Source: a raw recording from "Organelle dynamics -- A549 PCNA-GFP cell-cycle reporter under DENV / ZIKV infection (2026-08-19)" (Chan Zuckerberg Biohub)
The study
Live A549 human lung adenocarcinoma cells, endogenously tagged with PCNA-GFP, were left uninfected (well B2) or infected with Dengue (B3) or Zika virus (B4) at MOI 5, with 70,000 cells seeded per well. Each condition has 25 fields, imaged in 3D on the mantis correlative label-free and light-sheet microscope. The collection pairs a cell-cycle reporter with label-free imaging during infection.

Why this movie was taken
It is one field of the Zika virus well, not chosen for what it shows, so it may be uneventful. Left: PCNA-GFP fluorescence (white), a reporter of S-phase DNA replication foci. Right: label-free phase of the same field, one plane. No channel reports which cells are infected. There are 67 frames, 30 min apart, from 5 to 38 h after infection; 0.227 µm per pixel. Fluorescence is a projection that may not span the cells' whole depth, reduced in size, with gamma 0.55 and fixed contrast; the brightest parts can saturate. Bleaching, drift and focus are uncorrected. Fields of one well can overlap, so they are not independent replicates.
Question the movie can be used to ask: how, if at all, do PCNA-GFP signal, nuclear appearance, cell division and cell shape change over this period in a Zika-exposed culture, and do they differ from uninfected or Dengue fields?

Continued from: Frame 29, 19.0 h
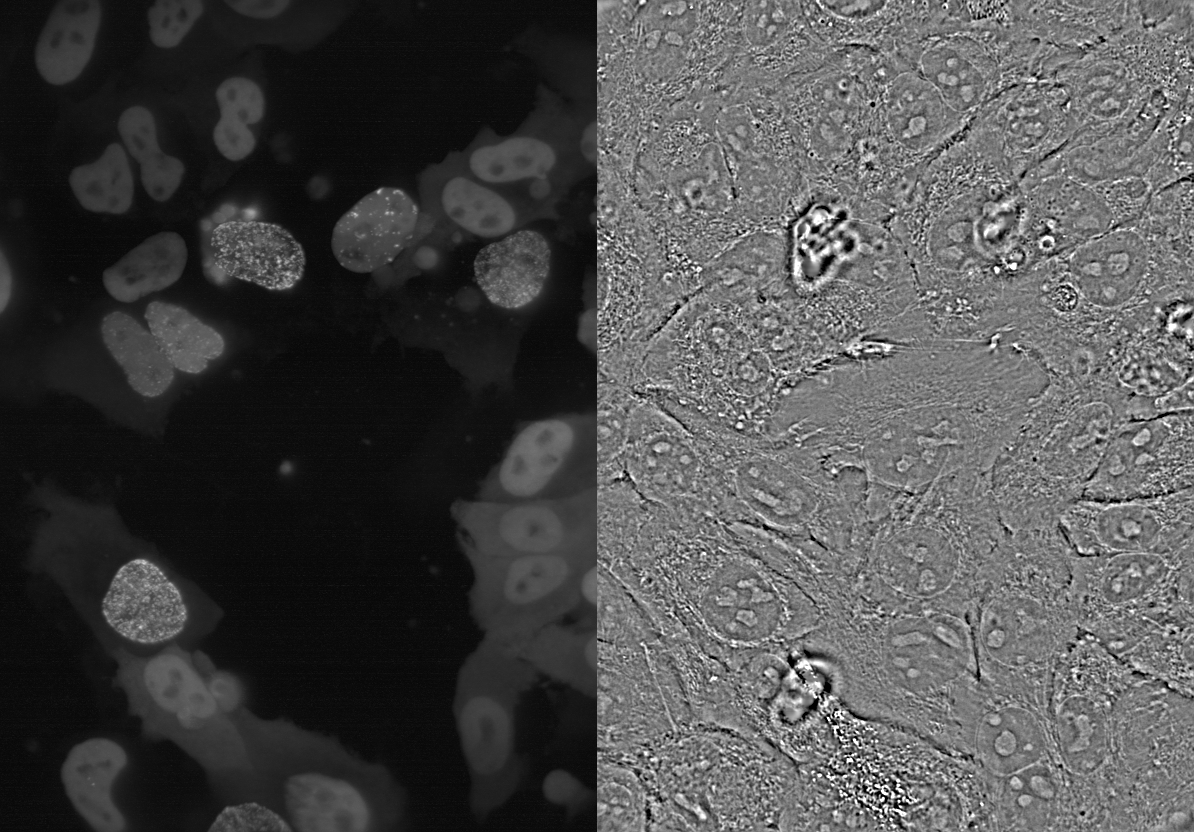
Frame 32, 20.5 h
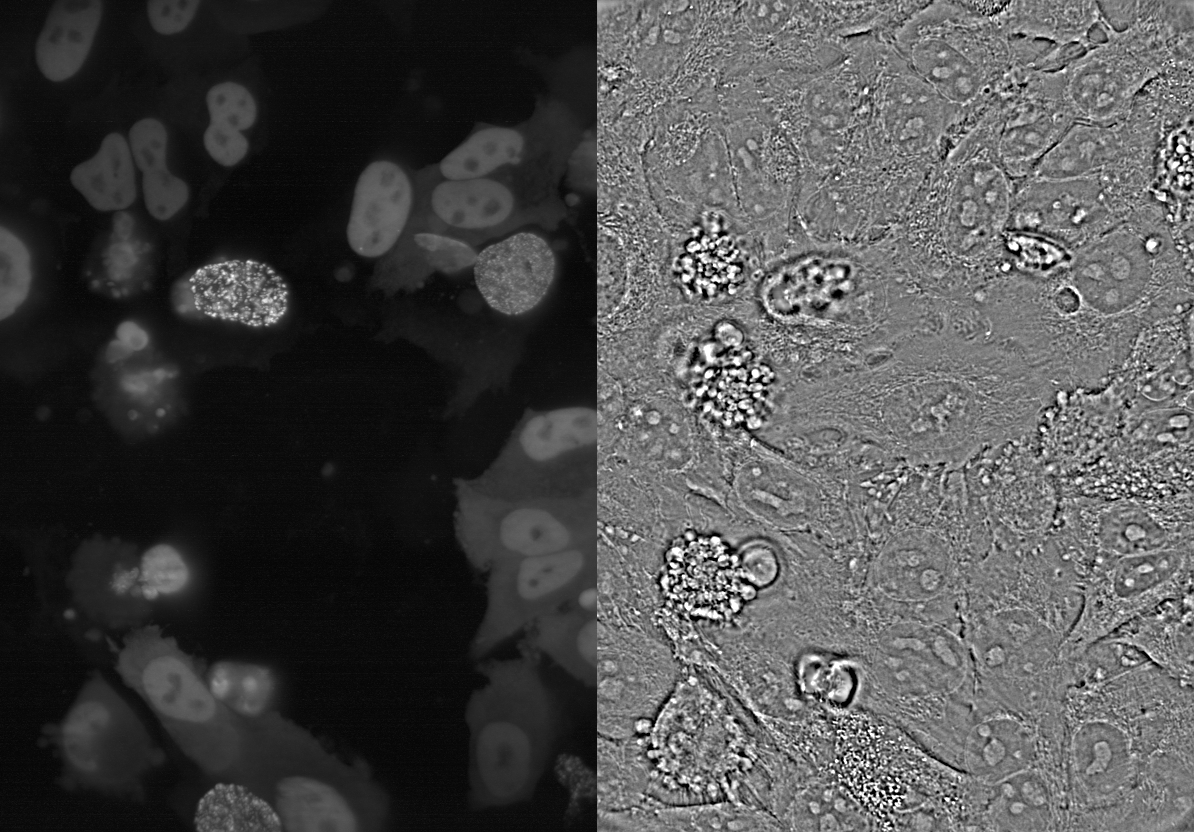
A burst of cell death now hits neighbouring cells at different cycle stages. The abutting pair, which had lost its replication foci by 17.5 h, and the smooth nucleus above it still look intact at 19.5 h. By 20.0 h their cells have contracted into refractile, blebbed bodies, and by 20.5 h PCNA lies in fragments. The speed and fragmentation favour apoptosis over mitosis. The pair collapses into one mass, which makes a single binucleate cell more plausible without proving it.

The lower-left replicating nucleus loses most of its foci by 20.0 h, about 11.5 h after entering S and without a large-cluster stage, and is condensed by 20.5 h, so PCNA probably left unfinished forks just before the cell collapsed. The misshapen G2 nucleus below may be following, as its cell retracts and blebs.

Other cells continue. The nucleus beside the central remnant has coarser foci, as in later S, while another to its right loses its last foci, probably entering G2. At the right, an unlabelled cell is rounded at 20.0 h and flat again at 20.5 h, probably dividing. Death around 20 h is early for Zika in A549 cells: with an epidemic strain, no apoptosis was detected at 24 h and mortality appeared at 48 h [PMC6912272]. Infection status remains unseen.

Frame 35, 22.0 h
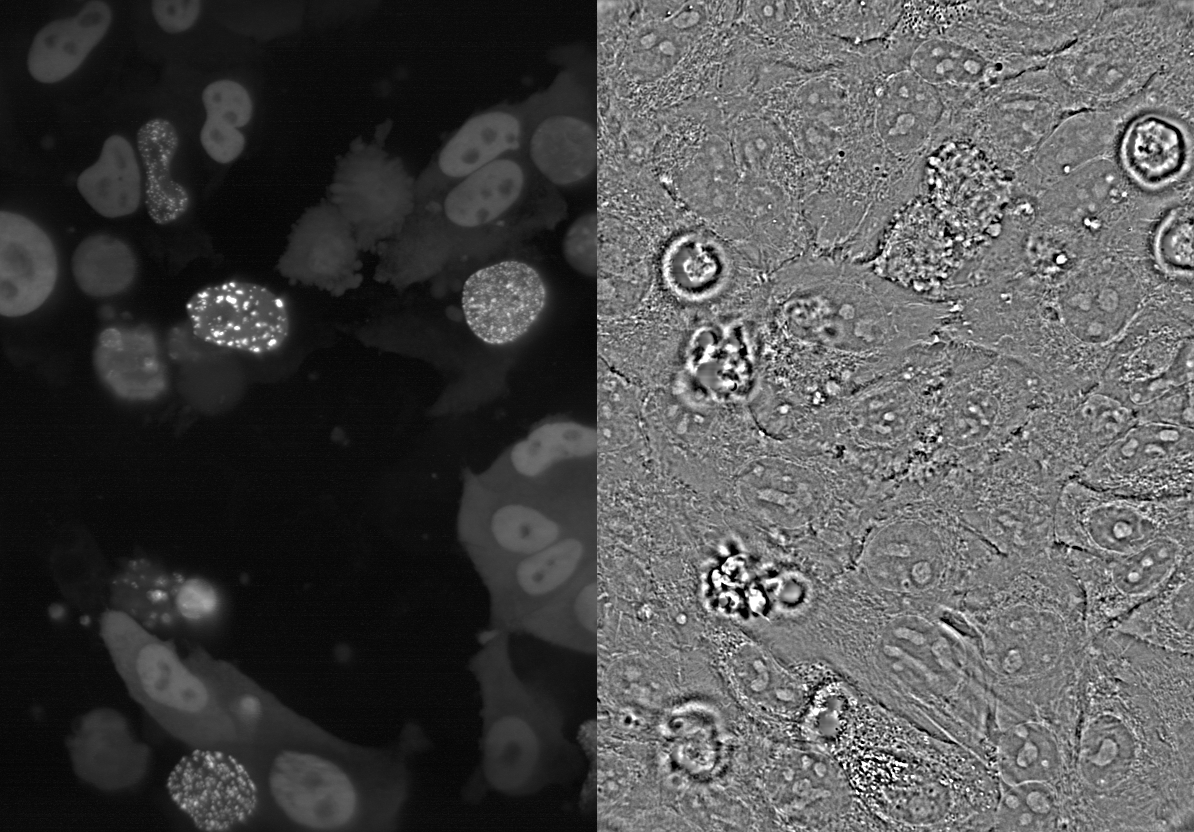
Division and DNA replication continue among the dying cells. The smooth, elongated nucleus at the upper right, probably in G2, disperses its PCNA as its cell rounds up by 21.5 h. By 22.0 h two blebbing daughters are spreading. A large central cell without detectable GFP retracts at 21.0 h, leaving retraction fibres, then respreads with two nuclei by 22.0 h, so it probably divided too.

Beside the central remnant, a nucleus passes into late S: its many foci give way to fewer, larger clusters. Another, at the right, gains brighter fine foci, as in earlier S. The waisted nucleus at the upper left is smooth until 21.5 h and focal at 22.0 h, so it has just begun S, while its neighbour stays smooth.

The misshapen G2 cell does die, collapsing by 21.0 h. It and several other dying cells then become smoother balls with dim, more even PCNA, possibly swelling as their membranes fail after apoptosis. Infection remains unproven as the cause.

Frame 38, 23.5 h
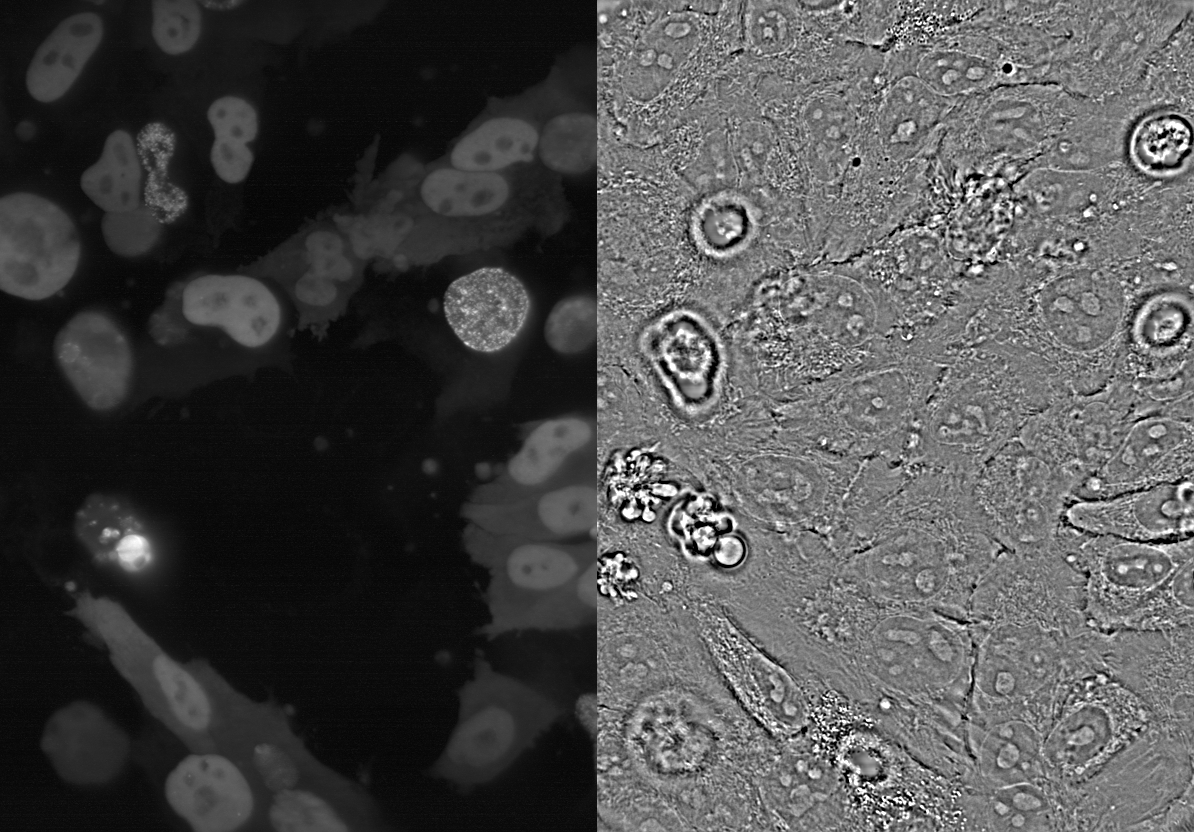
Two cells finish replicating their DNA while others round up and die. Beside the central remnant, the late-S nucleus loses nearly all its large PCNA clusters between 22.0 and 22.5 h and is smooth by 23.5 h. The lower nucleus goes more gradually, with fewer foci at 23.0 h and none by 23.5 h. Both have probably unloaded PCNA on entering G2. The waisted and right-hand nuclei remain in S phase.

The two new daughters respread and rebuild nuclei from 22.5 h. One has a nucleus split into several lobes, possibly from uneven chromosome segregation, though envelope reassembly can also give lobes. Its sister looks lumpier and more refractile at 23.5 h, so its fate is uncertain.

At the left edge, two blebbed clusters without clear GFP appear at 23.5 h, suggesting fresh apoptosis in unlabelled cells. A spindly cell nearby and one at the right narrow and pull away from their neighbours, which could be early death, rounding for mitosis, or simple retraction. An older dying cell becomes a smooth-edged ball, supporting late swelling. Infection remains a possible, unshown cause.

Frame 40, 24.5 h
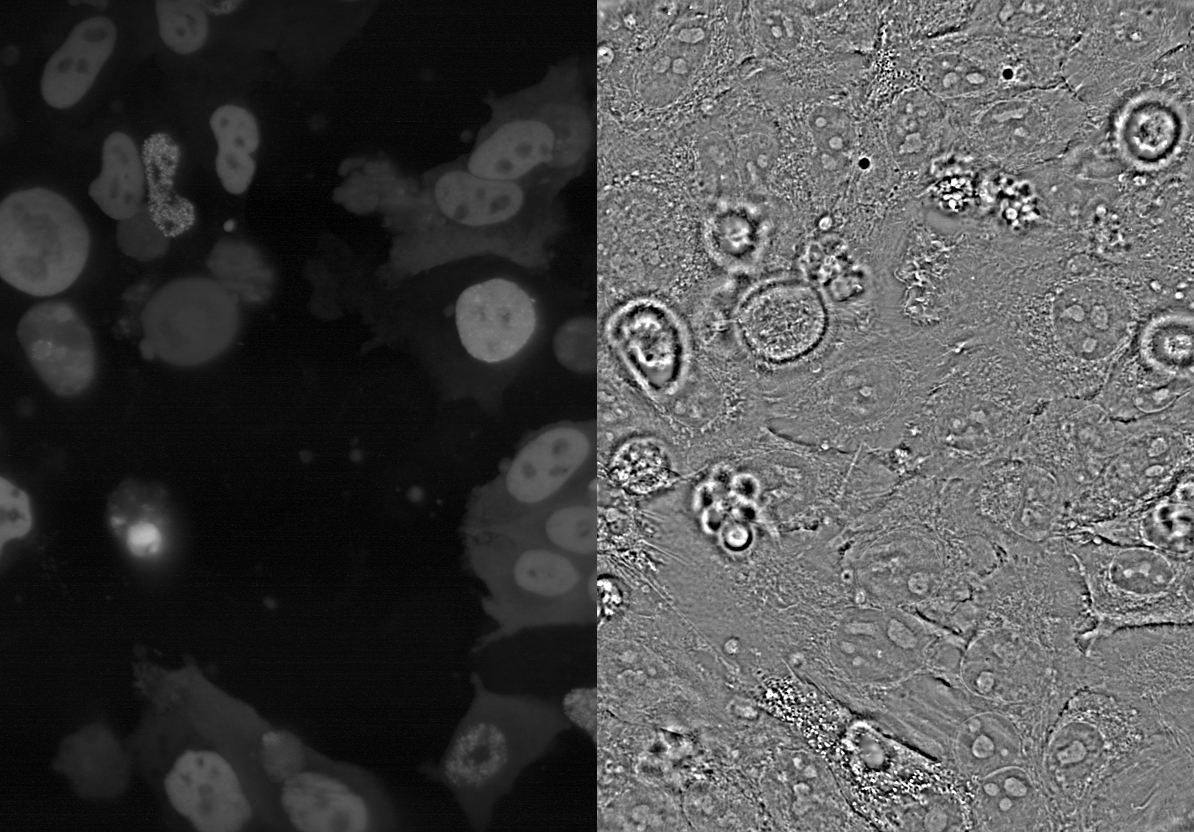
The cells here are now dying soon after division, while others still move through the cycle. Both daughters of the 21.5 h mitosis appear to die: the one with the lobed nucleus contracts into a blebbed body by 24.0 h, and its lumpy sister balls up and splits into two clusters by 24.5 h. A faulty mitosis could explain paired death, as could infection or other stress inherited from the mother. The two spindly cells were also dying: the lower-left one blebs along its length at 24.0 h and has collapsed out of its place by 24.5 h, while the right-edge one becomes a blebbed cluster.

The G2 cell beside the central remnant instead becomes a smooth ball with dispersed PCNA by 24.5 h. This fits mitotic entry after only about 2 h of G2, though no chromosome plate is visible.

The right-hand nucleus loses most of its foci in an hour without a coarse late-S stage, although other nuclei keep theirs. Its forks may have stalled or stopped, or the nucleus may have moved partly out of the imaged depth. The lower-right nucleus gains foci from 24.0 h, entering S phase.

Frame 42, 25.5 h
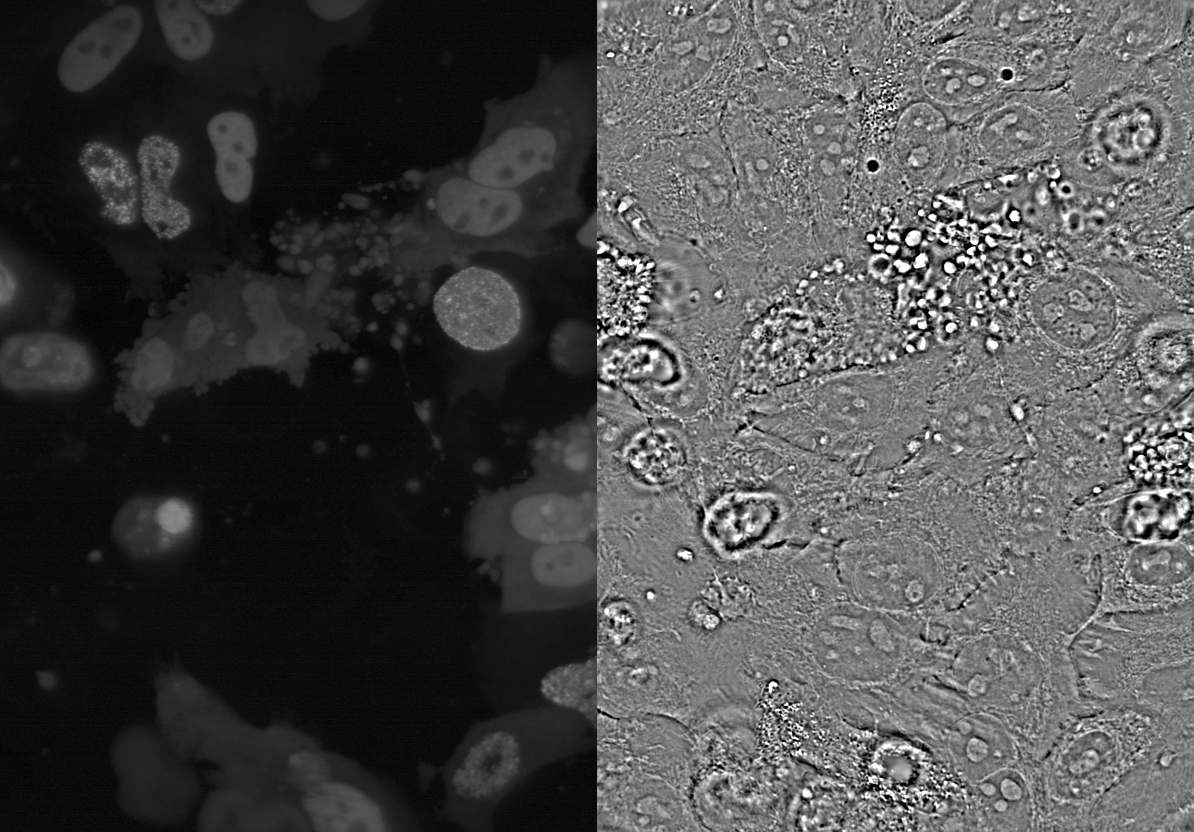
Two labelled cells pass through mitosis, one of them badly. The central cell was indeed in mitosis and has now left it, probably with badly partitioned chromosomes. Its smooth ball flattens by 25.0 h into a sheet with ruffled, blebbing edges. By 25.5 h the sheet holds at least three faint nuclei: one rounded, one small and one large and lobed. Envelopes probably re-formed around separated chromosome groups, as after multipolar or lagging segregation; no boundary shows whether cytokinesis succeeded. At the lower edge, the G2 nucleus that finished S by 23.5 h loses its outline and nucleoli by 25.0 h as its cell retracts and PCNA spreads through it, so it enters mitosis after about 1.5 h of G2.

The smooth neighbour of the waisted nucleus fills with PCNA foci between 25.0 and 25.5 h, so it enters S phase. The round right-hand nucleus regains fine foci, so its replication had not ended.

Death continues alongside: the apoptotic daughters' fragments scatter, while the uppermost of three clustered right-edge nuclei disappears into a blebbed mass. Where the spindly cell died, a ball with dim, even PCNA has appeared beside an older corpse.

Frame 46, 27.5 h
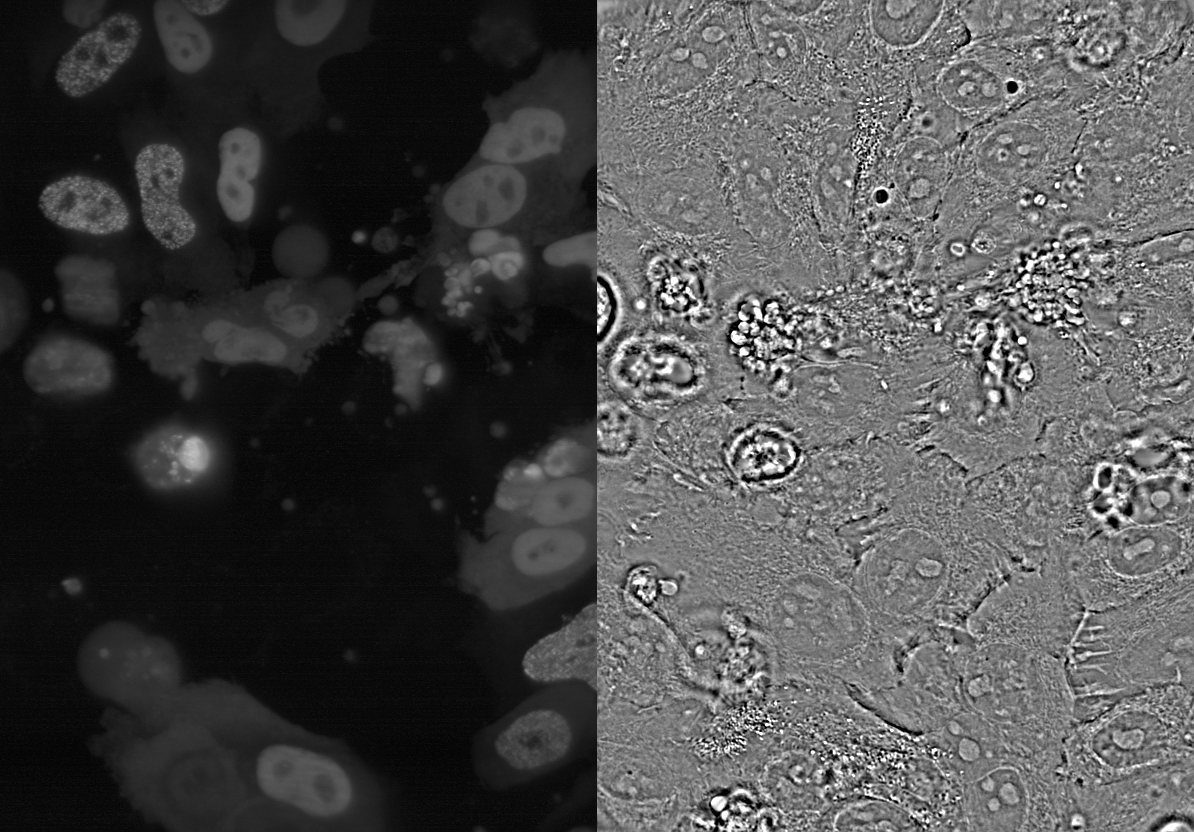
Cells are leaving S phase by dying as well as by finishing replication, yet division still succeeds elsewhere. The round right-hand nucleus loses its fine PCNA foci between 25.5 and 26.0 h, about 11 h after entering S, becomes angular by 27.0 h, and by 27.5 h its cell is a blebbed cluster holding PCNA fragments. As in the cell lost at 20 h, PCNA left the replication sites before the collapse and without a large-cluster stage. Replication could have finished, but aborted synthesis in an already failing cell is at least as plausible.

The lower-edge mitotic cell completes division: by 26.5–27.5 h it is flat, a nucleus with a nucleolus has re-formed in it, and a second, similarly dim nucleus lies beside it, with PCNA still mostly cytoplasmic. An unlabelled central cell retracts at 26.0 h and is flat again by 26.5 h, possibly dividing.

The badly divided central cell shows four nuclei or nuclear lobes by 27.0 h, strengthening the case for abnormal segregation. Its left part then contracts into an apoptotic-looking cluster while the rest stays flat with a lobed and a curled nucleus, so cytokinesis had probably separated them.

The smooth upper-left nucleus becomes focal by 27.0 h, entering S phase, and the waisted nucleus and its neighbour keep replicating. Infection status remains unknown.

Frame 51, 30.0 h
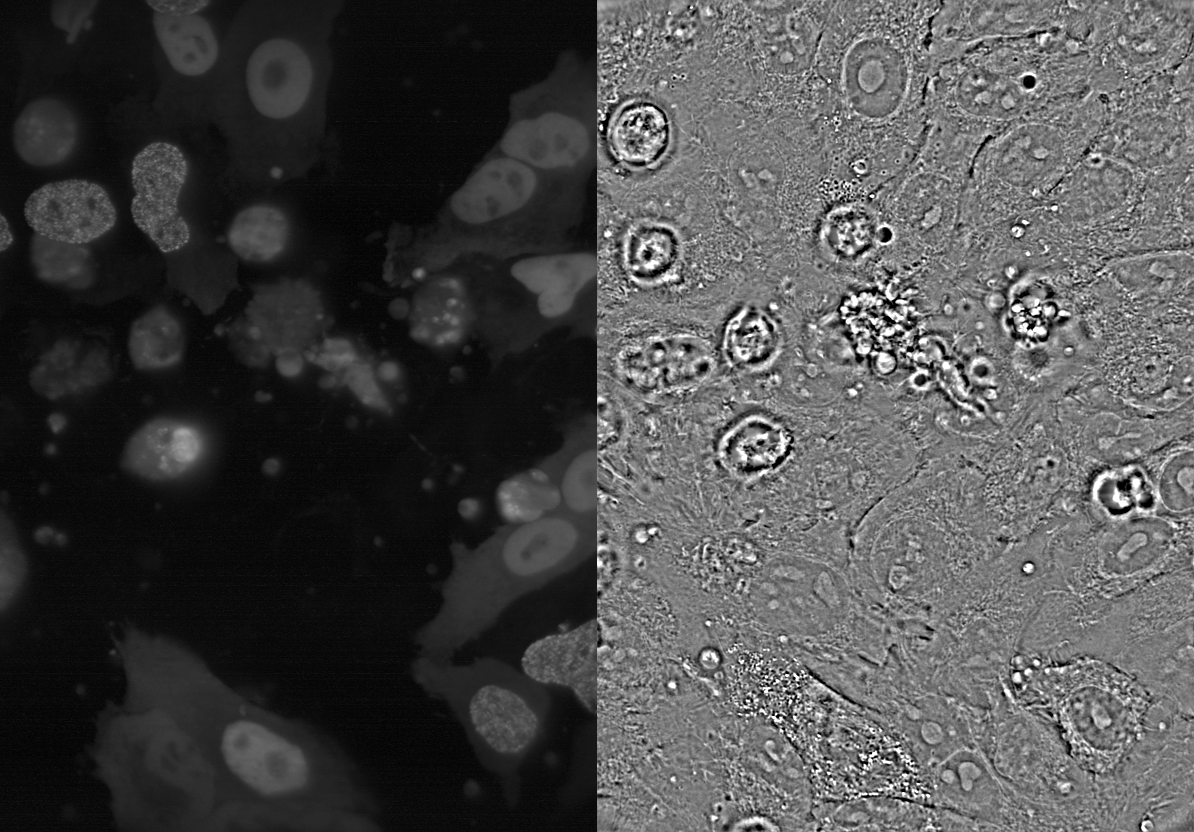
Death now outpaces division: cells in S phase, after replication and after faulty mitosis all collapse, although one unlabelled cell still divides. That cell, at the lower right, loses its nuclear outline at 28.5 h and at 29.0 h is retracted on fibres with two dense, curved bands like separating chromosomes. By 29.5 h it is flat again.

The upper-left nucleus that had recently entered S still has PCNA foci at 28.0 h, but loses them and shrinks by 28.5 h as its cell blebs widely. PCNA fragments follow at 29.0 h. After only about 1.5 h of S it cannot have finished, so replication was aborted. The smooth, narrow nucleus beside the waisted one condenses even faster, within 30 min by 28.0 h.

Both corpses then become round, smooth-edged balls with more even PCNA, by 30.0 and 29.5 h respectively. This repeats the earlier sequence and supports membrane failure and swelling about 1.5 h after apoptotic-looking collapse.

The surviving part of the badly divided cell contracts into a blebbed mass by 29.0 h, so neither part lasts long after abnormal segregation. The waisted nucleus, its neighbour and the lower-right nucleus keep their replication foci, although the lower-right cell retracts and looks granular, perhaps from stress. Virus-induced death remains plausible but unproven.

